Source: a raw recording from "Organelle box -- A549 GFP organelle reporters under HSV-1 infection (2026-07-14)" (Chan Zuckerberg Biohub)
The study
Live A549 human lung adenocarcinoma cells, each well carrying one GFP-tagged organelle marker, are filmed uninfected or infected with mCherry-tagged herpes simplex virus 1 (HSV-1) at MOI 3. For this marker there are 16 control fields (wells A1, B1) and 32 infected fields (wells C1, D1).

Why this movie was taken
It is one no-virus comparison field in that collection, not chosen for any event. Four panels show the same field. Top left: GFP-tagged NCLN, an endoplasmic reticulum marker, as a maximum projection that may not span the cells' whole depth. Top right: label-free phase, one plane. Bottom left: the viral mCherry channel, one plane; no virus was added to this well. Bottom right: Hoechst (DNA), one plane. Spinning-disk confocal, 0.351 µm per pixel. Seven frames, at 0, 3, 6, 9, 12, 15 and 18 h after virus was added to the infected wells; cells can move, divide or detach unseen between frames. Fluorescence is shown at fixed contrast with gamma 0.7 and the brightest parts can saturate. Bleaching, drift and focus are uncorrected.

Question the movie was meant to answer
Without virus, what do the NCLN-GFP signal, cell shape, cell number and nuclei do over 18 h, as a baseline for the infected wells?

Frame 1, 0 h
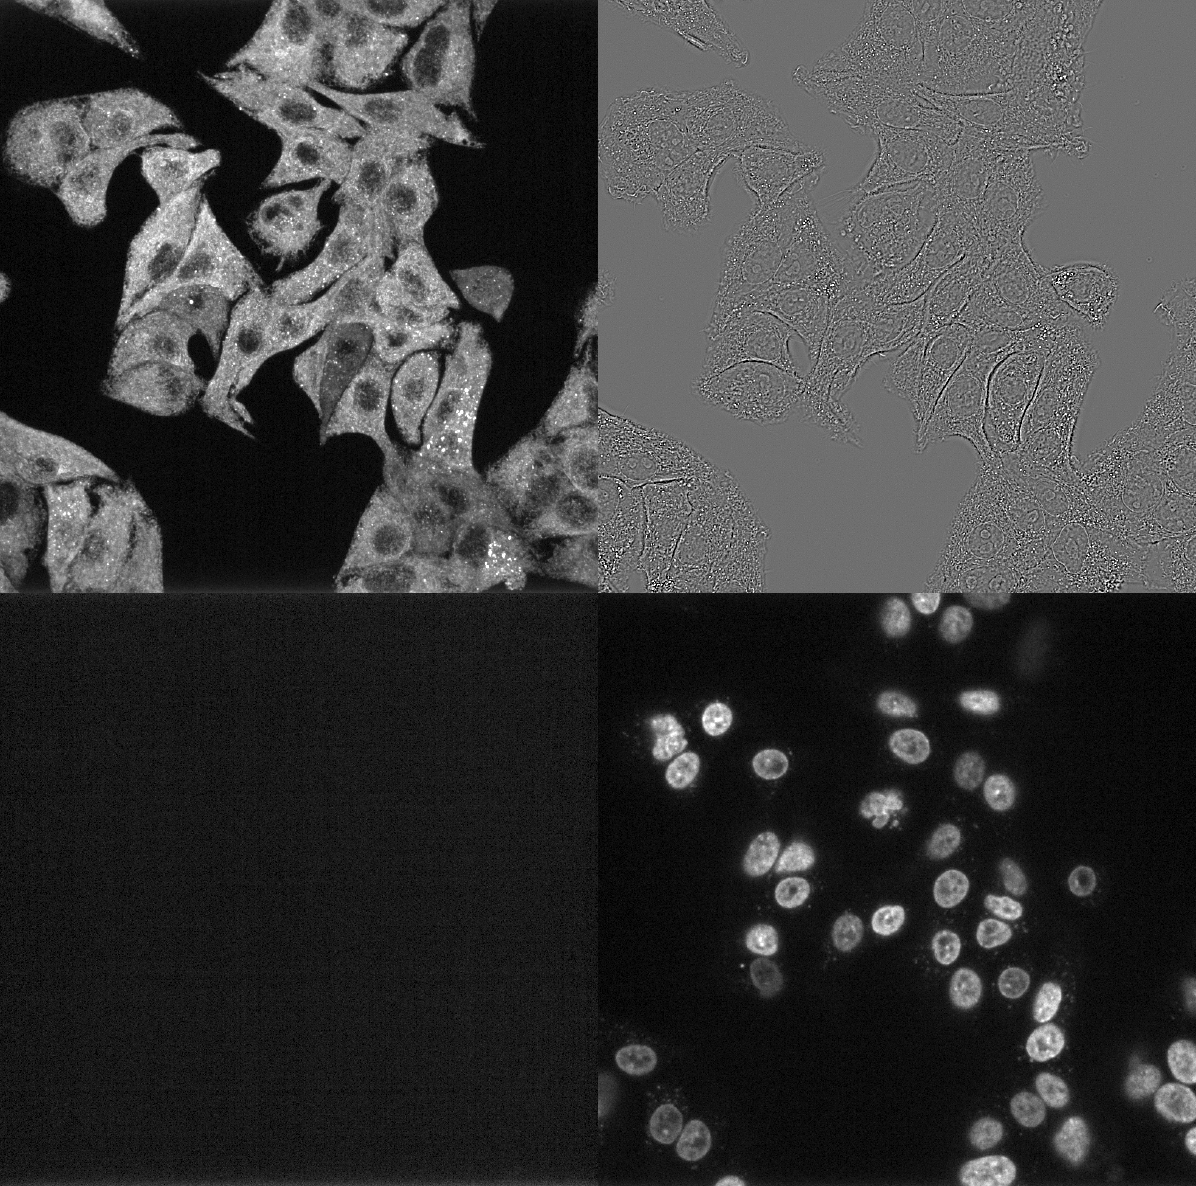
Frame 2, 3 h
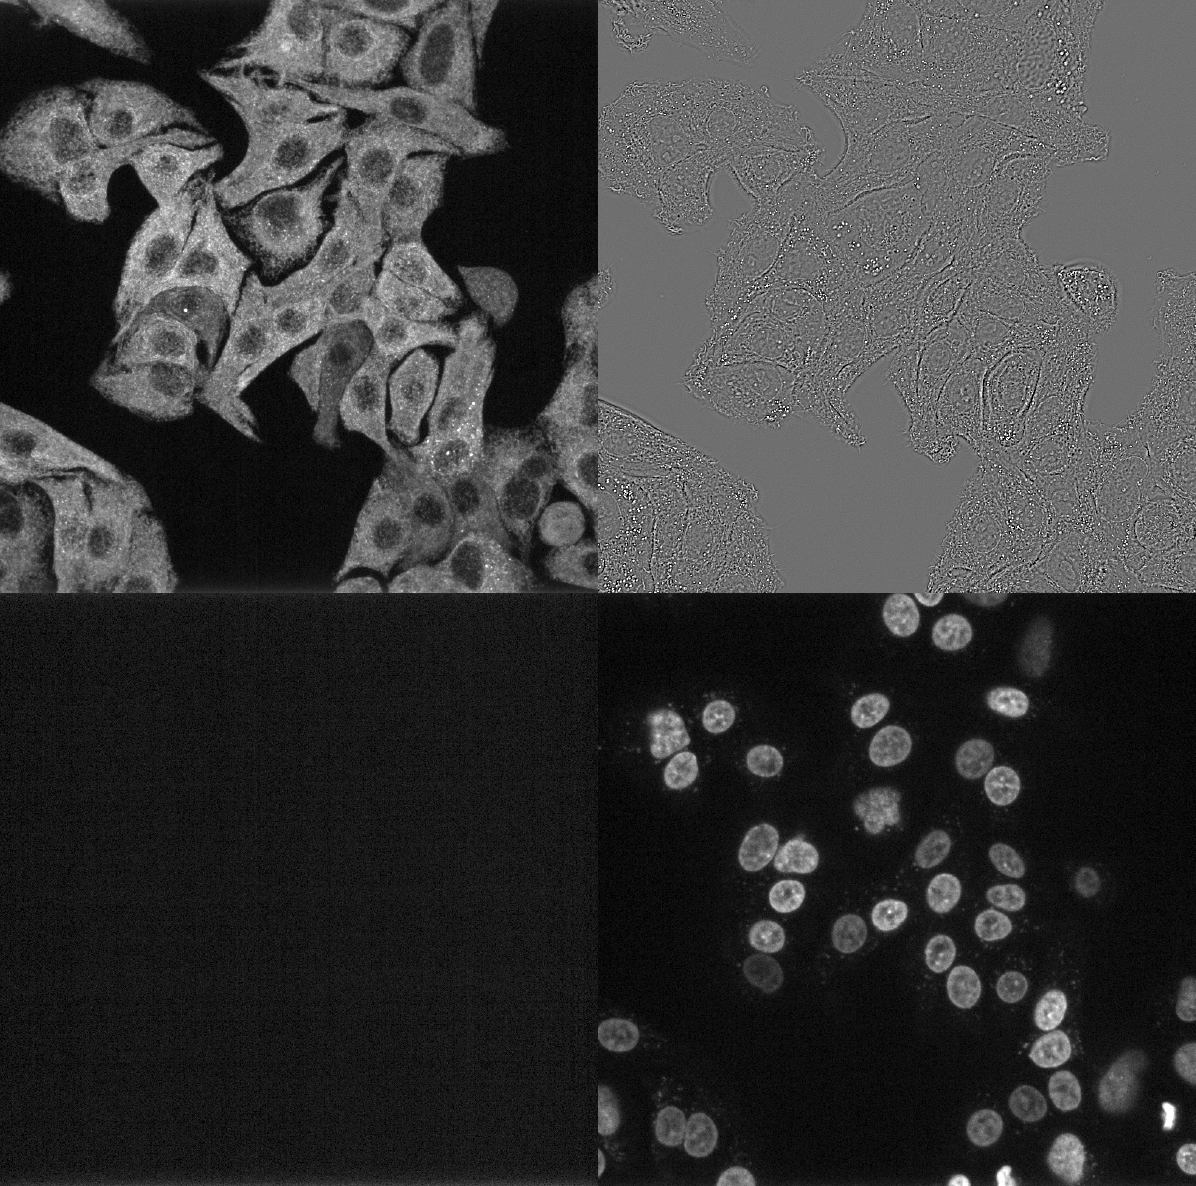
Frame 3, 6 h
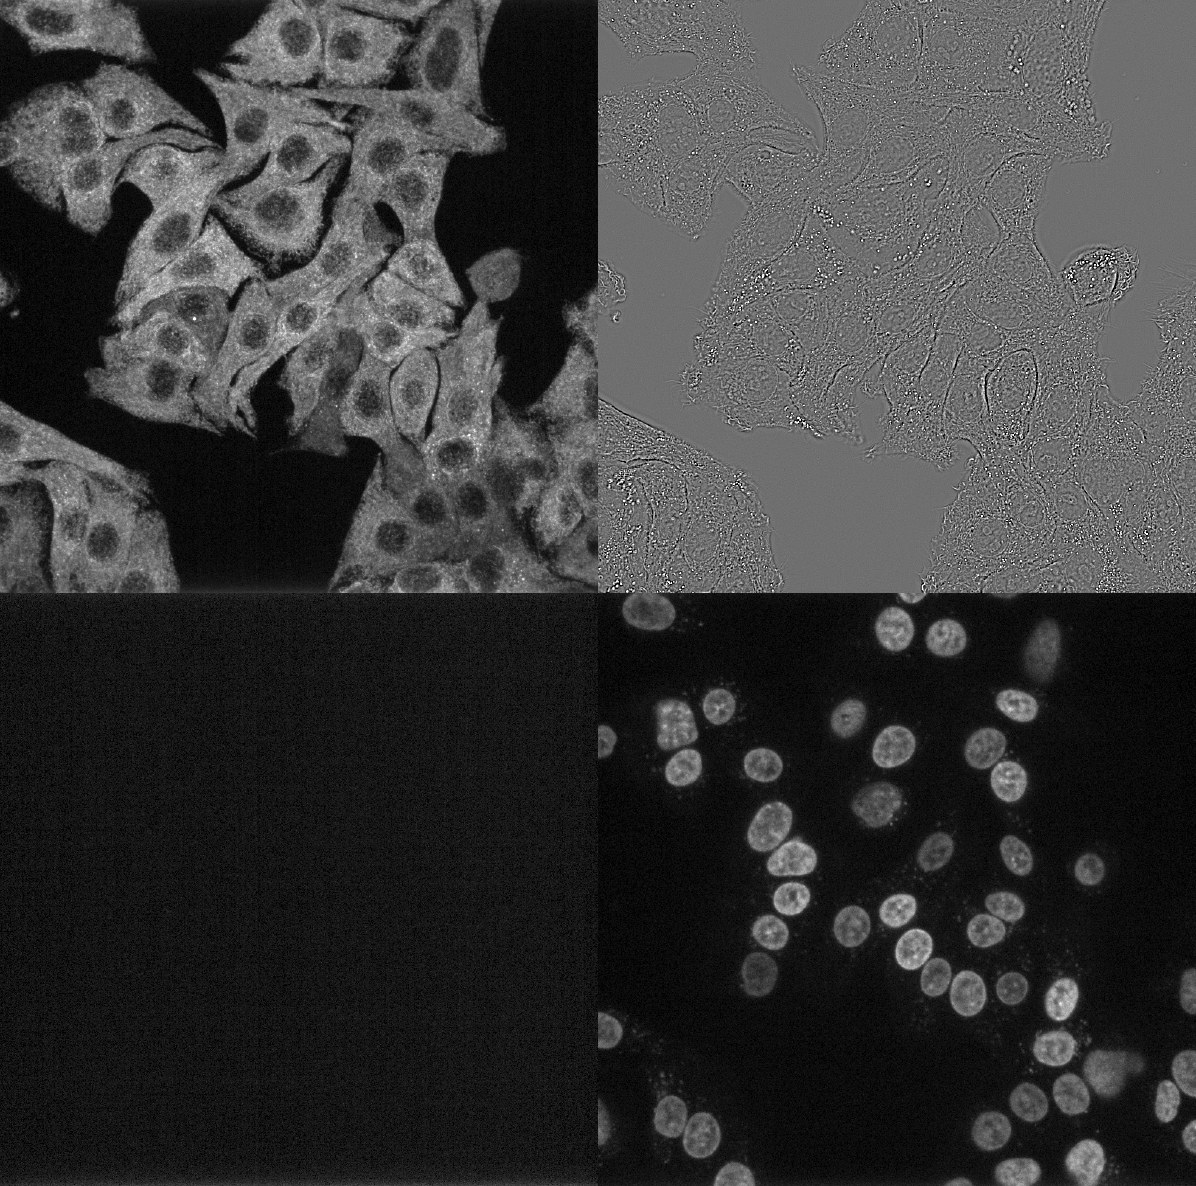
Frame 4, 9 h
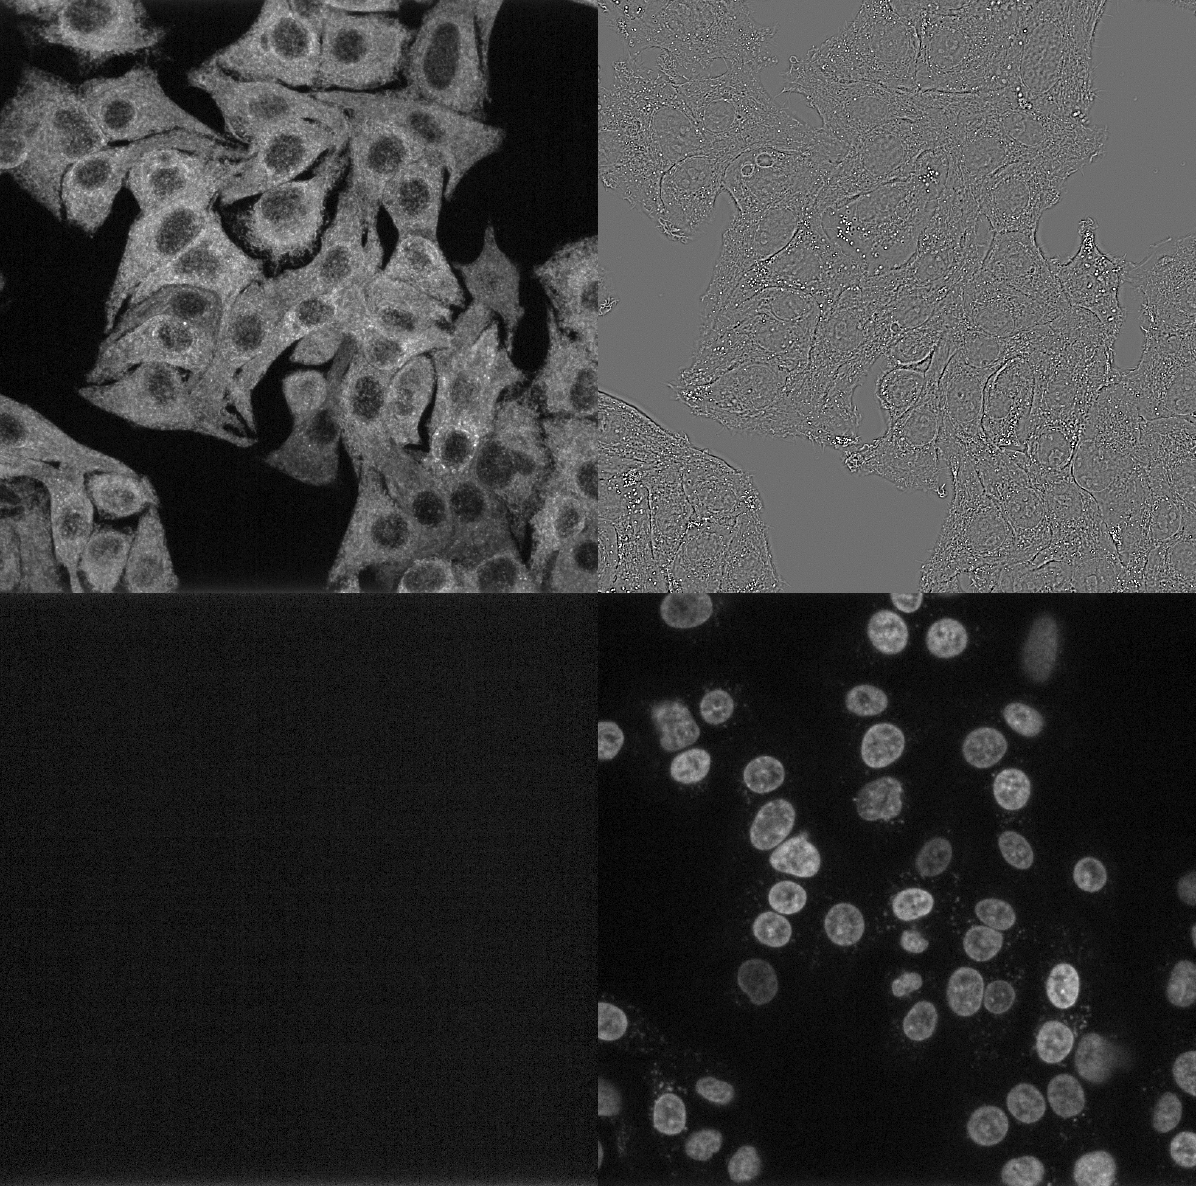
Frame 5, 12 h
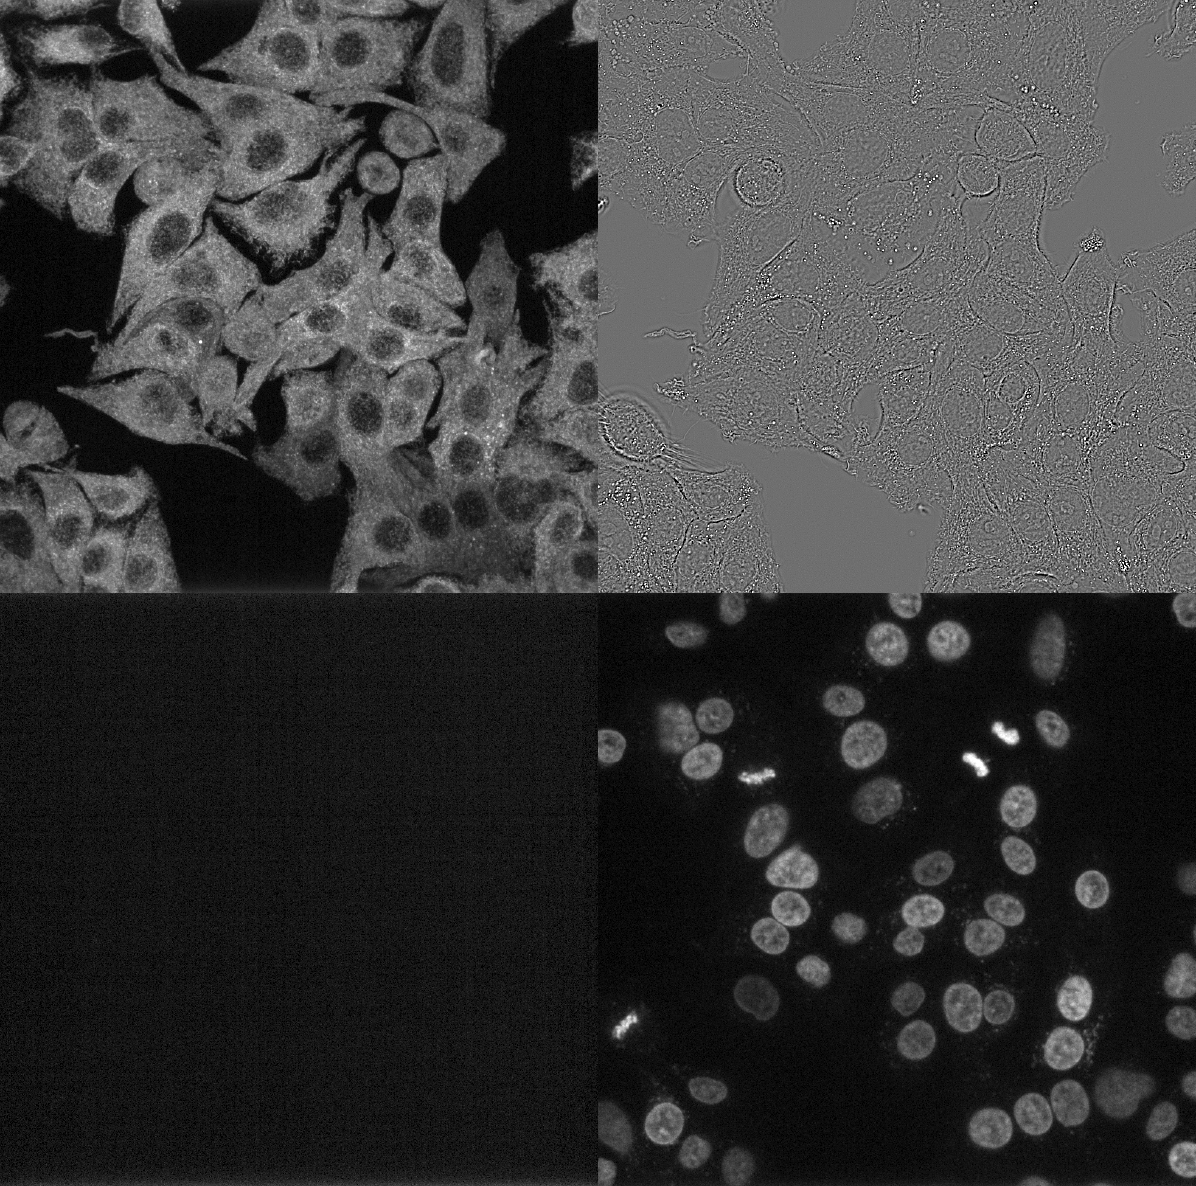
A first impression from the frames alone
A cell keeps a strand-edged, ER-poor margin for 18 h without visibly dividing. In the frames, NCLN-marked ER spreads from a spiky core at 0 h to a broad polygon by 3 h. It never reaches the edge: strands end at a dark margin that is still present and wider at 18 h, while most neighbours carry NCLN close to their borders. Phase shows no bare substrate there, so the margin is probably thin lamella or an overlapping neighbour. ER sheets and tubules normally follow microtubules outward, so a stable deficit on one side suggests altered microtubule or actin organisation, retrograde flow pulling ER inward, or a very thin, flat cell. Neighbours divide while this cell does not visibly divide, which would fit a large arrested or polyploid cell. A neighbour overlapping the margin would normally add NCLN signal, so its darkness needs explaining.

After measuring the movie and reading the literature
A spreading cell keeps an ER-poor rim
One uninfected lung cancer cell kept a dark border with little tagged ER protein in six of six frames from 3 to 18 h, but a few neighbours had at least as much dark border, and the images cannot prove whether it is thin cytoplasm or a narrow gap.

First, what failed. The claim that the dark border is cytoplasm needs a membrane dye or z-stack; neither is available. My substitute, phase texture, failed its control: a visible gap crossed by fibres in control A_1_6 at 9 h passes as 'not bare' exactly as the border does. The idea that such borders follow mitosis also did poorly: 1 of 4 followed mitoses fits.

What is seen is simple. In one uninfected cell, the NCLN-marked ER is a compact spiky core at 0 h and a broad polygon by 3 h. In six of six frames from 3 to 18 h a dark, strand-edged border separates it from its neighbours, with median width 2.2 µm at 3 h and 3.6 µm at 18 h, not rising steadily. At 0 h the dark zone is partly open dish with fibres, so the persistence is 15 h. It is not unique: by dark fraction of territory it ranks third to eighth among 34-45 nuclei, though that measure counts true gaps too.

I still think a thin lamella is the likeliest reading. Its inner part contains sparse ER and vesicles, and deep-margin GFP is above edge-matched bare substrate, clearly at 9, 15 and 18 h. Against this, phase texture overlaps bare, and faint GFP could be strands or glow. A narrow gap remains possible for the outer rim. The maximum projection may also have missed basal ER, since its range is not stated; display scaling is an unlikely cause because bright neighbours adjoin at fixed contrast.

The reader missed the nucleus: large, lobed and with puncta at 0 h (solidity 0.92, 5th percentile). That suggests, without showing, an abnormal mitotic exit before filming. DNA content cannot be read from one drifting plane. Lobed nuclei do not consistently predict dark borders: no correlation in the main field or B_1_4, some in A_1_6.

Arrest, polyploidy, microtubule, actin and flow explanations are all untested. Not dividing in 18 h says little. In A_1_6, cells at the site of an anaphase have similar borders, but descent is inferred from position and the mother already had fringed borders.

The nearest paper I opened describes thin peripheries with tubular, microtubule-aligned ER. What is left as new is one A549 example lasting 15 h. The record has no paper. For the baseline, the practical point is that dark borders occur without virus, so they should not alone be scored as ER withdrawal in infected wells.

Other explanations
1) Narrow gap with fibres for the outer rim: about 30%. For: failed phase control and texture overlap. Against: persists 15 h in a closing monolayer; GFP excess at 9, 15, 18 h.
2) Re-spreading after mitosis as a general cause: about 15%. For: compact ER and fibres at 0 h; A_1_6 site with anaphase at 9 h has rims at 12-18 h. Against: of 4 mitoses followed by eye, 3 (main 12 h, main 15 h, B_1_2 6 h) left no comparable wide rim in later frames; the A_1_6 mother already had fringed dark borders at 6 h.
3) Abnormal mitotic exit, large polyploid cell: about 20% for this nucleus. For: lobed and large, no visible sister. Against: ploidy unmeasurable; lobed nuclei do not predict rims in general (rank correlation with solidity p>0.2 in 6 of 6 main frames and none in B_1_4; p<=0.05 in 3 of 6 A_1_6 and 1 B_1_2 frame, uncorrected).
4) Arrest or senescence: about 10%. Non-division in 18 h is uninformative; no marker.
5) Specific microtubule, actin or retrograde-flow change: about 10%, untested.
6) Neighbour overlap: about 5%; would add NCLN signal.
7) Projection missing basal ER: about 15%. Neighbours show ER to the edge, but a thin basal layer could lie below the range.
8) Display or bleaching: unlikely; contrast is fixed, bright neighbours adjoin.
Rivals overlap and do not sum to 100%.

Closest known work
Nearest: PMC8355327 (passages read): in Vero and MRC5 cells the periphery is thin with dense actin and the ER there is tubular, aligned with microtubules in lamellae. Same: sparse tubules in a thin edge. Left as new: only one A549 example with NCLN lasting 3-18 h.
PMC8732269 (passages read): p180 loss clusters dense ER while the periphery stays tubular. Differs: knockouts.
PMC13064307 (passages read): coronin-null Dictyostelium have an actin-rich, ER-free front. Differs: amoeba, mutant, migrating.
PMC13672370 (passages read): mitotic slippage gives deformed tetraploid nuclei. Same: lobed nucleus. Differs: ploidy unknown here; no ER rim in the passages read.
PMC8327139 (abstract only): NOMO, whose complex includes nicalin (PMC7505659, abstract only), affects ER sheets.

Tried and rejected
Phase texture as proof of cytoplasm: rejected after the A_1_6 9 h gap gave the same result. Post-mitotic re-spreading as a general cause: not supported, 1 of 4 mitoses; many of the 47 automatic 'mitosis' detections were bright interphase nuclei, so only those clear by eye were counted. Lobed nucleus predicts rim: inconsistent between fields. Dark-band count mixes gaps and rims and, like a check, misbehaves at 3 h in B_1_2 and B_1_4. Hoechst DNA content, focus (edge-sharpness percentile 8-63) and mean phase: inconclusive. A check cropped the mCherry panel by mistake. The 0 h margin value in a check is invalid.

